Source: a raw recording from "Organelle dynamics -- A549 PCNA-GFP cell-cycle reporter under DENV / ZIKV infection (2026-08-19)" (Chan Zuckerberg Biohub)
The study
Live A549 human lung adenocarcinoma cells, endogenously tagged with PCNA-GFP, were left uninfected (well B2) or infected with Dengue (B3) or Zika virus (B4) at MOI 5, 25 fields per condition, seeded at 70,000 cells per well. They were imaged in 3D on the mantis correlative label-free and light-sheet microscope. The collection records organelle and cell-cycle dynamics during infection.

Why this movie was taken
It is one field of the Zika well, not chosen for what it shows; other fields of the well may overlap it and are not independent replicates. Left panel: PCNA-GFP fluorescence (white), a cell-cycle reporter that marks DNA replication foci in S phase. Right panel: label-free phase of the same field, one plane. No channel reports which cells are infected. 67 frames, 30 min apart, 5 to 38 h after infection; virus was added before filming. 0.227 µm per pixel. Fluorescence is a projection that may not span the full cell depth, shown at gamma 0.55 with fixed contrast; the brightest parts can saturate. Bleaching, drift and focus are uncorrected.

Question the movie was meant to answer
How do the PCNA signal, cell-cycle state and appearance of cells in a Zika-exposed well behave over time, compared with uninfected and Dengue wells?

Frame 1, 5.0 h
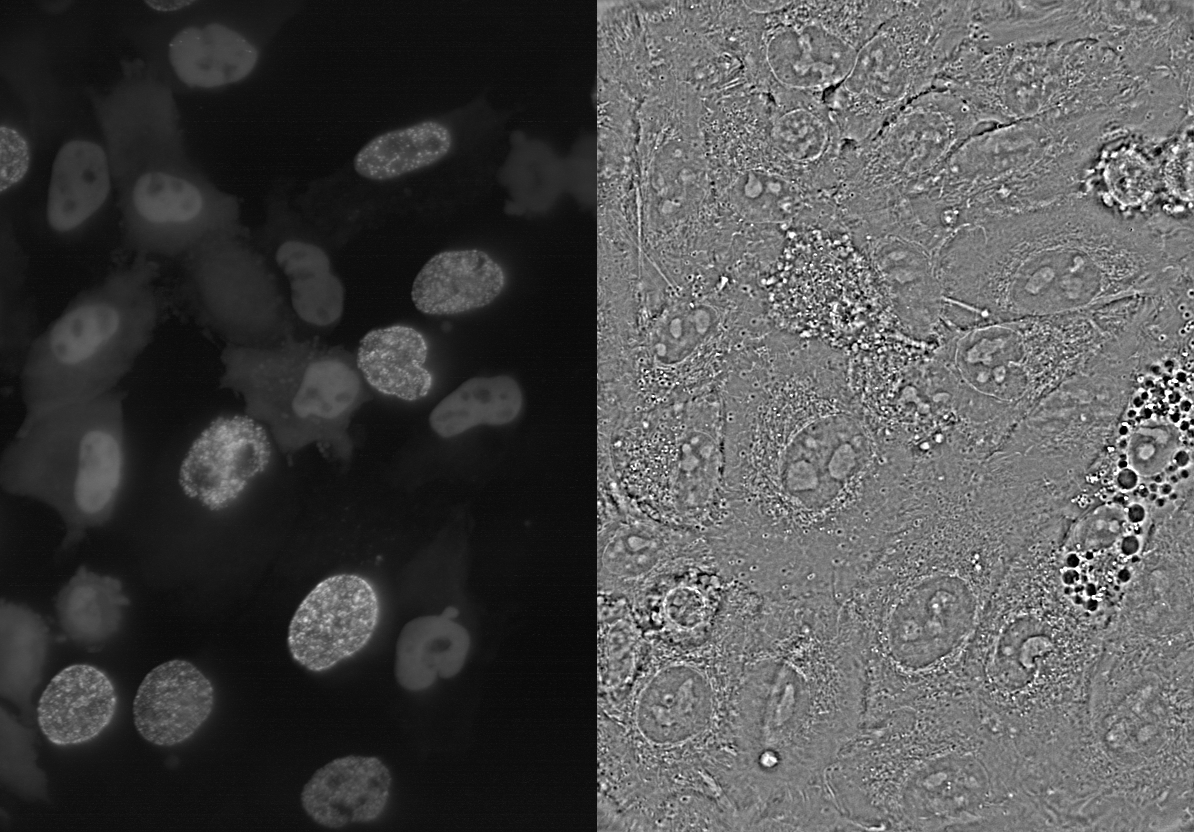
These A549 cells, an epithelial-like lung carcinoma line, form a nearly continuous sheet and divide without synchrony. PCNA is the sliding clamp that holds DNA polymerases on the template. Soluble PCNA fills the nucleoplasm outside S phase, and loaded clamps gather into replication foci during S. In other work, these foci progress from many fine spots in early S to rims around the nucleus and nucleoli in mid S, then to a few large clusters in late S. Zika copies its RNA on remodelled ER membranes in the cytoplasm, so any effect on PCNA would be indirect, through stress, checkpoint signalling or death.

At 5 h the population is still cycling: roughly nine nuclei carry PCNA foci. Most are finely speckled, some with a brighter nuclear edge, and one central nucleus has coarser grains crowded around its dark nucleoli, so its stage within S is less certain. The others hold diffuse PCNA, which fits G1 or G2 but cannot separate them, and several also show it in the cytoplasm.

Phase shows mostly flat cells with clear nucleoli. A few rounded, granular cells lie in adjacent pairs, which fits daughters born just before filming. One vesicle-rich granular cell near the centre, a cell group packed with dark droplets or vacuoles, and an indented nucleus with a bleb could reflect stress. Without an infection marker or earlier frames, none of this can be assigned to Zika.

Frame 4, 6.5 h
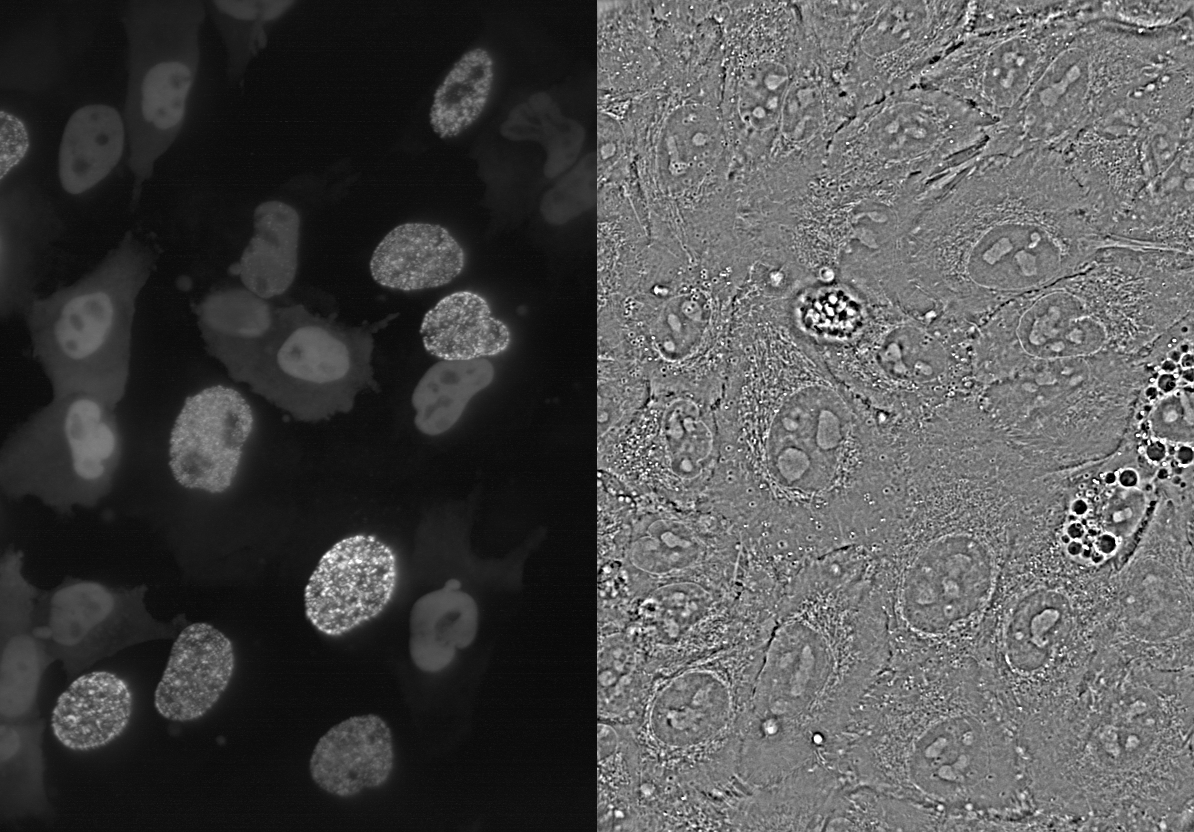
S-phase cells are moving through replication at different stages. In the central nucleus, the coarse PCNA grains around the nucleoli give way over 1.5 h to a finer, more even speckle, but the foci never disappear, so clamps stay loaded and replication continues; rearranged replication sites or a focus shift could explain the change. In the large nucleus below it and the lobed one, foci become brighter and more distinct, so replication continues there too.

The paired rounded, granular cells at the upper right and lower left have flattened, and their PCNA now outlines nuclei. They are probably newly divided daughters respreading into G1; the division itself was not seen.

The granular, non-nuclear-looking cell near the centre goes the other way, contracting from a spread shape into a compact ball packed with vesicles, its PCNA still dim and showing no clear nucleus. It is probably dying, but a single death this early cannot be attributed to Zika.

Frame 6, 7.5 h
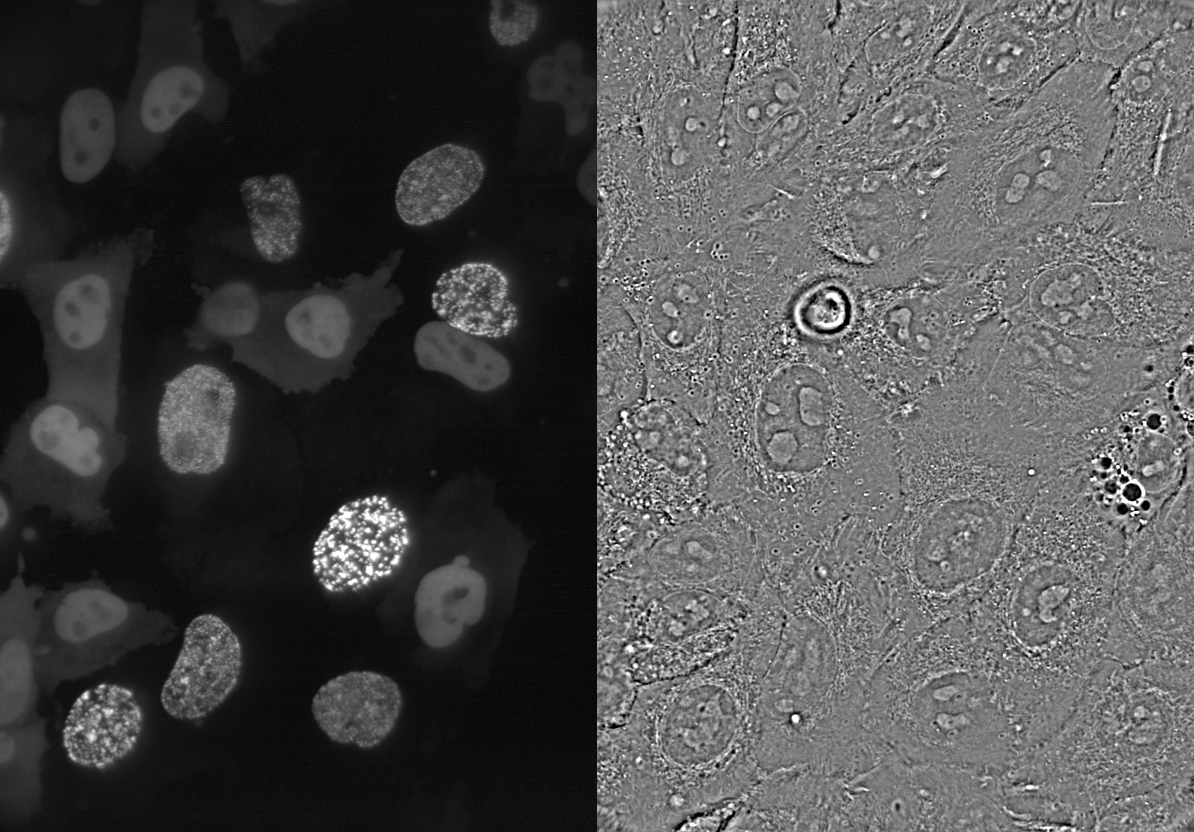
Replication advances in several cells, and one cell enters S phase. The indented nucleus above the dying cell held even PCNA at 6.5 h, has scattered foci by 7.0 h, and is filled with fine foci by 7.5 h. This fits G1 ending, with origins firing and clamps loading. In the large nucleus below centre, fine speckles become fewer, larger and much brighter foci within an hour. The lobed and lower-left nuclei coarsen similarly, probably moving toward mid or late S as neighbouring replicons cluster in later-replicating chromatin. Brightness is a poor measure of loading here because the foci may saturate.

The central nucleus keeps a fine speckle and a brighter rim while enlarging, so it is still in S.

The dying cell has shrunk from a vesicle-packed ball to a smaller, smoother, refractile sphere that keeps dim, even PCNA, consistent with apoptotic condensation. Continued S entry and progression show no general replication block, but these cells' infection status is unknown.

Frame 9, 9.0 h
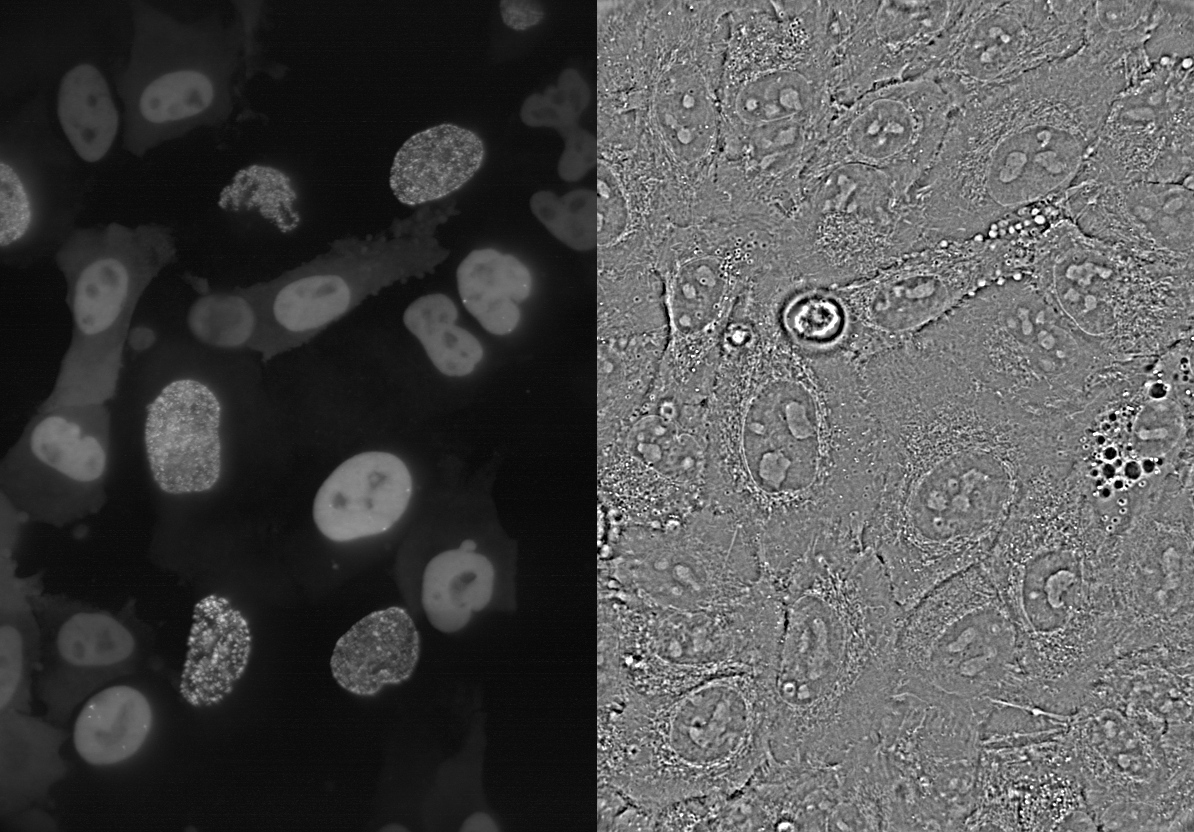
Three cells complete bulk DNA replication. In the large nucleus below centre and the lobed nucleus on the right, PCNA condenses into fewer, larger foci by 8.0 h, then becomes diffuse by 8.5 h apart from a few small dots. The lower-left nucleus follows about half an hour later. This is the late-S pattern: the last, probably heterochromatic, domains finish and clamps return to the nucleoplasm, leaving dark nucleoli and a few late sites. Having just left S, these cells can now be called G2, which diffuse PCNA alone could not show.

The kidney-shaped nucleus develops sharper, coarser foci, while the central nucleus keeps its fine speckle, so S continues in both. The newly S-phase nucleus above the dying cell becomes deeply concave yet keeps its foci; mechanical deformation or early damage could explain this.

The dying cell persists as a refractile ball, with a small PCNA-containing body nearby, possibly an apoptotic fragment. Three completed S phases argue against a field-wide replication arrest, but not against effects in individual infected cells.

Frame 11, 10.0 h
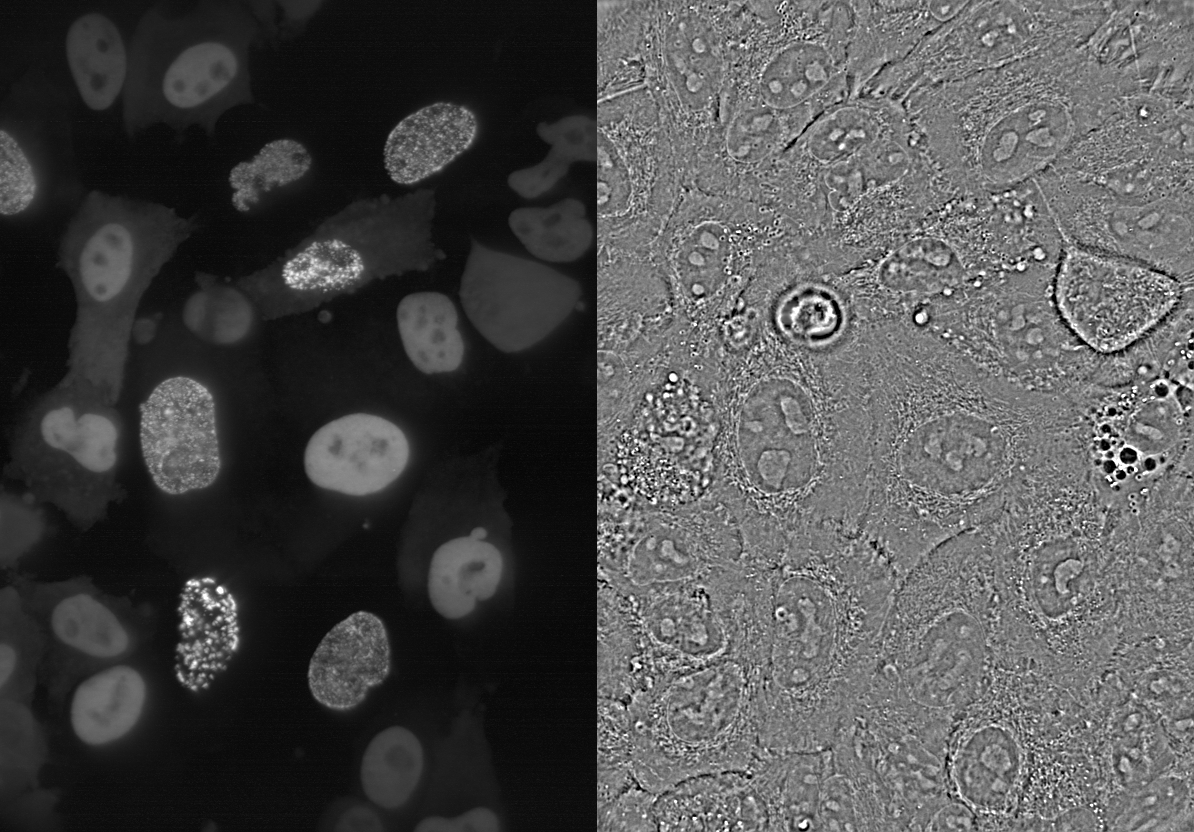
The lobed cell on the right has probably entered mitosis: its nuclear envelope appears to have broken down between 9.5 and 10.0 h, letting PCNA spread through the whole cell, while phase shows the body contracting from its neighbours with no nucleus or nucleoli. It still held a few PCNA dots at 9.5 h, so G2 after bulk replication lasted only about 1 to 1.5 h, which is short. Chromosomes are not resolved, so abnormal envelope rupture remains possible until division is seen.

The elongated cell beside the dying one goes from G1 into S, its even nuclear PCNA becoming dense bright foci within 30 min as clamps load. The kidney-shaped nucleus gathers fewer, larger foci, moving toward late S. The large nucleus below centre loses its last dots, supporting G2.

The concave nucleus partly rounds up and keeps its foci, favouring deformation over damage. On the left, a vesicle-packed mass now covers an increasingly folded nucleus; this could be stress or an overlying cell.

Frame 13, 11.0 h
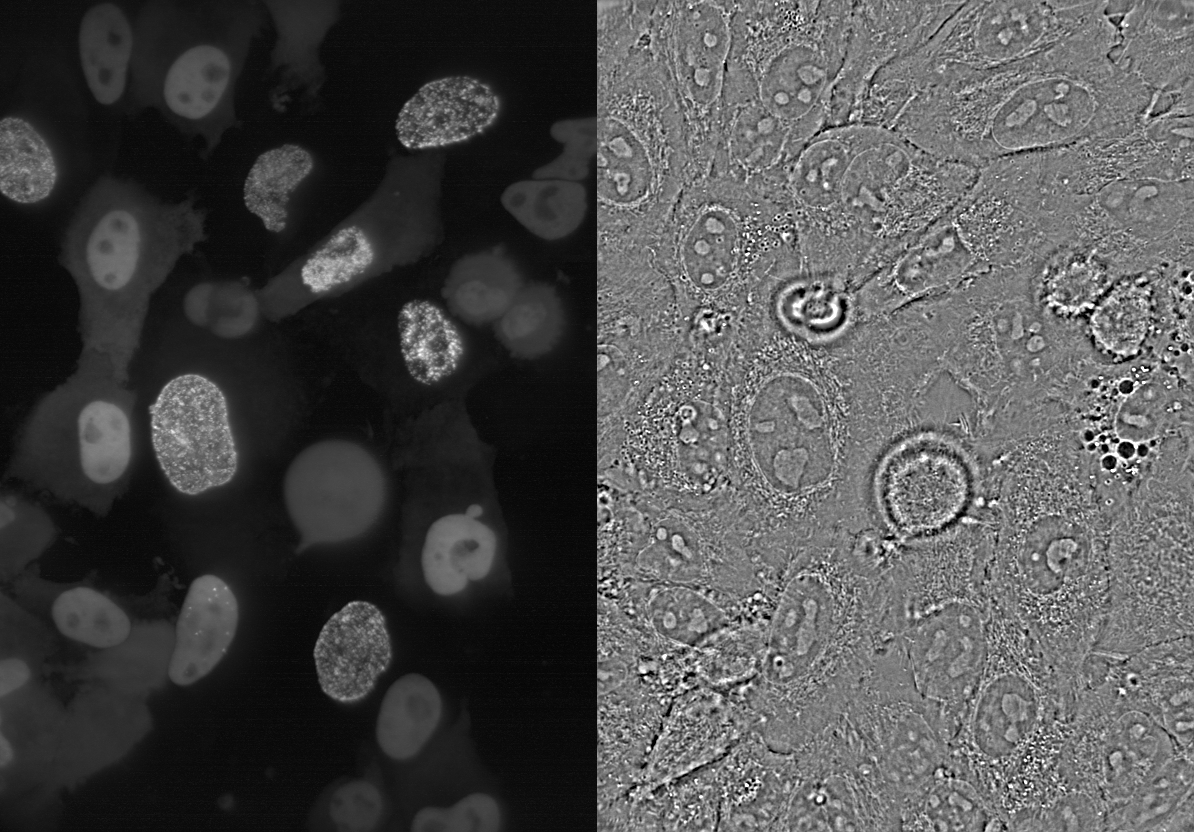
All three cells that finished S phase by about 9 h have now gone on to mitosis, so no G2 checkpoint is holding them. The lobed cell has divided: by 10.5 h it is two rounded daughters, and by 11.0 h each is regaining a nuclear PCNA signal as envelopes re-form and import resumes. That excludes the abnormal rupture I left open.

The lower-left cell has lost its nuclear boundary by 10.5 h, then spreads into two adjoining granular bodies with dim, diffuse PCNA, probably daughters. The large cell below centre loses its dark nucleoli at 10.5 h, consistent with prophase, and by 11.0 h is a sphere filled evenly with PCNA. Its G2 lasted about 2 h, so the lobed cell's short G2 is less exceptional.

The kidney-shaped nucleus drops from many bright foci to a few dots, finishing S. The nucleus beside the new daughters loads bright foci within 30 min, apparently entering S. The folded left nucleus smooths as its vesicle mass flattens, weakening the stress reading.

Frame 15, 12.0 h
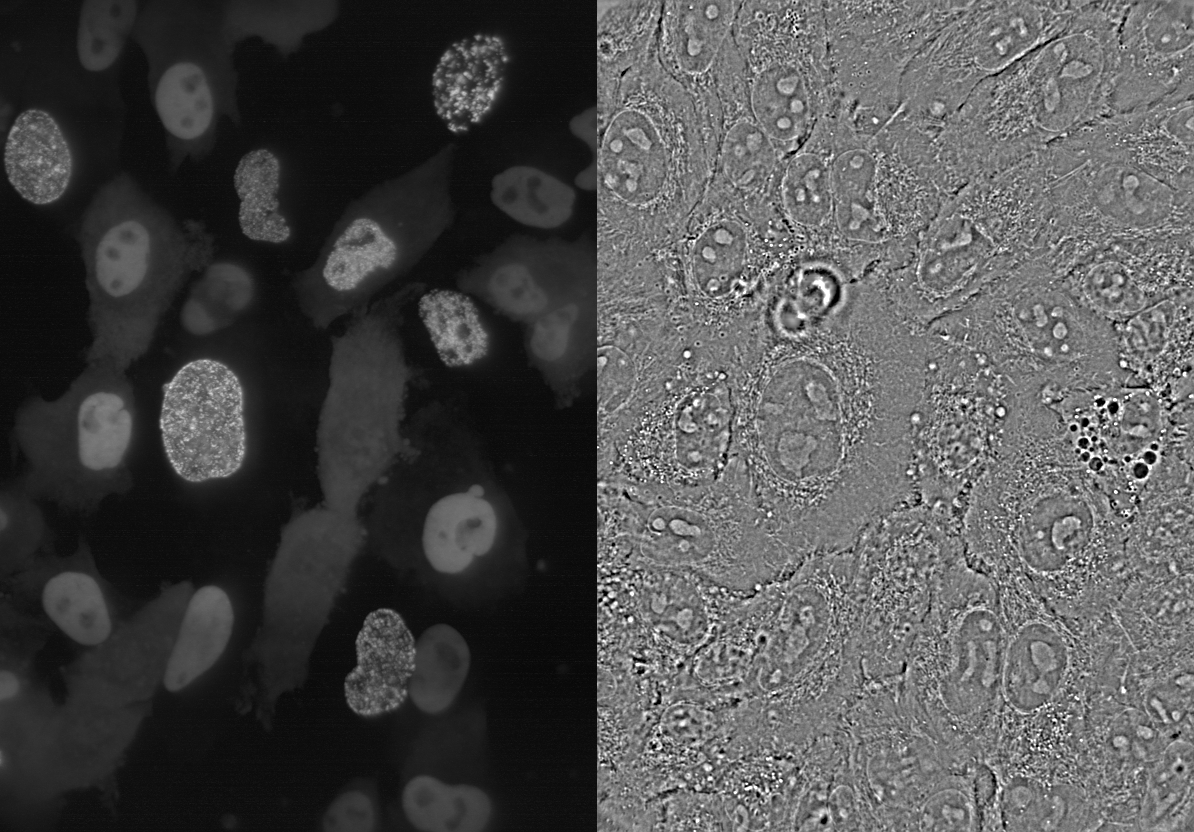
The large mitotic cell has divided, so the third cell that finished S phase together by about 9 h also completes the cycle. Its sphere has become two ruffled, spreading daughters by 11.5 h. By 12.0 h they flatten and move apart but still meet at a narrow waist, probably before abscission. PCNA remains diffuse and dim in both, with no clear nuclear enrichment. The lobed cell's daughters meanwhile flatten and show distinct PCNA-bearing nuclei and nucleoli, so recovery of nuclear PCNA differs between sister pairs. Slower import or cell-to-cell variation could explain this; it does not identify Zika infection.

The upper-right nucleus progresses toward late S, its fine foci coalescing into fewer, large bright clusters. The kidney-shaped nucleus loses its last dots, placing it in G2. The concave nucleus keeps fine foci about five hours after they appeared, still compatible with ongoing S. The lower speckled nucleus indents where a neighbouring nucleus crowds against it yet keeps its foci, again favouring mechanical deformation.

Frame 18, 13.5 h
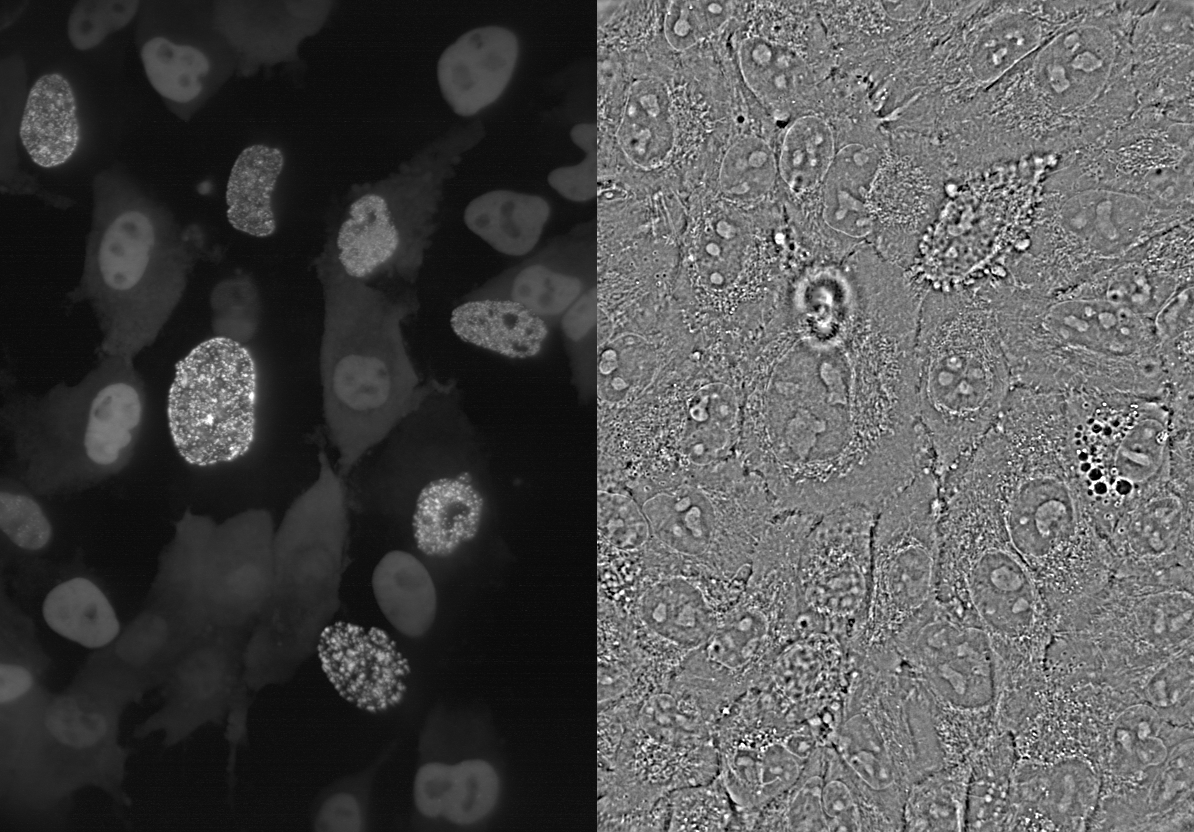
Cells continue to enter S phase, finish it and divide. The indented nucleus with a bleb keeps even PCNA until 12.5 h, has small foci by 13.0 h and is full of them by 13.5 h, as origins fire and clamps load. If this is the nucleus I flagged at 5 h, its shape did not prevent S entry. The upper-right nucleus thins to a few large clusters and is diffuse by 13.0 h, moving from late S into G2.

The elongated diffuse nucleus near the lower-left daughters, probably the kidney-shaped one, loses its boundary by 12.5 h, and two granular, probable daughter bodies follow at 13.0 h. The upper daughter of the large cell regains clear nuclear PCNA while its sister lags, so re-import differs even between sisters.

Foci coarsen in the central nucleus, which gains a brighter rim, and in the lower nucleus, which rounds up as its neighbour moves off, supporting mechanical indentation. The elongated S-phase cell contracts, flattens and contracts again with bleb-like edges yet keeps its PCNA foci, so death is not established.

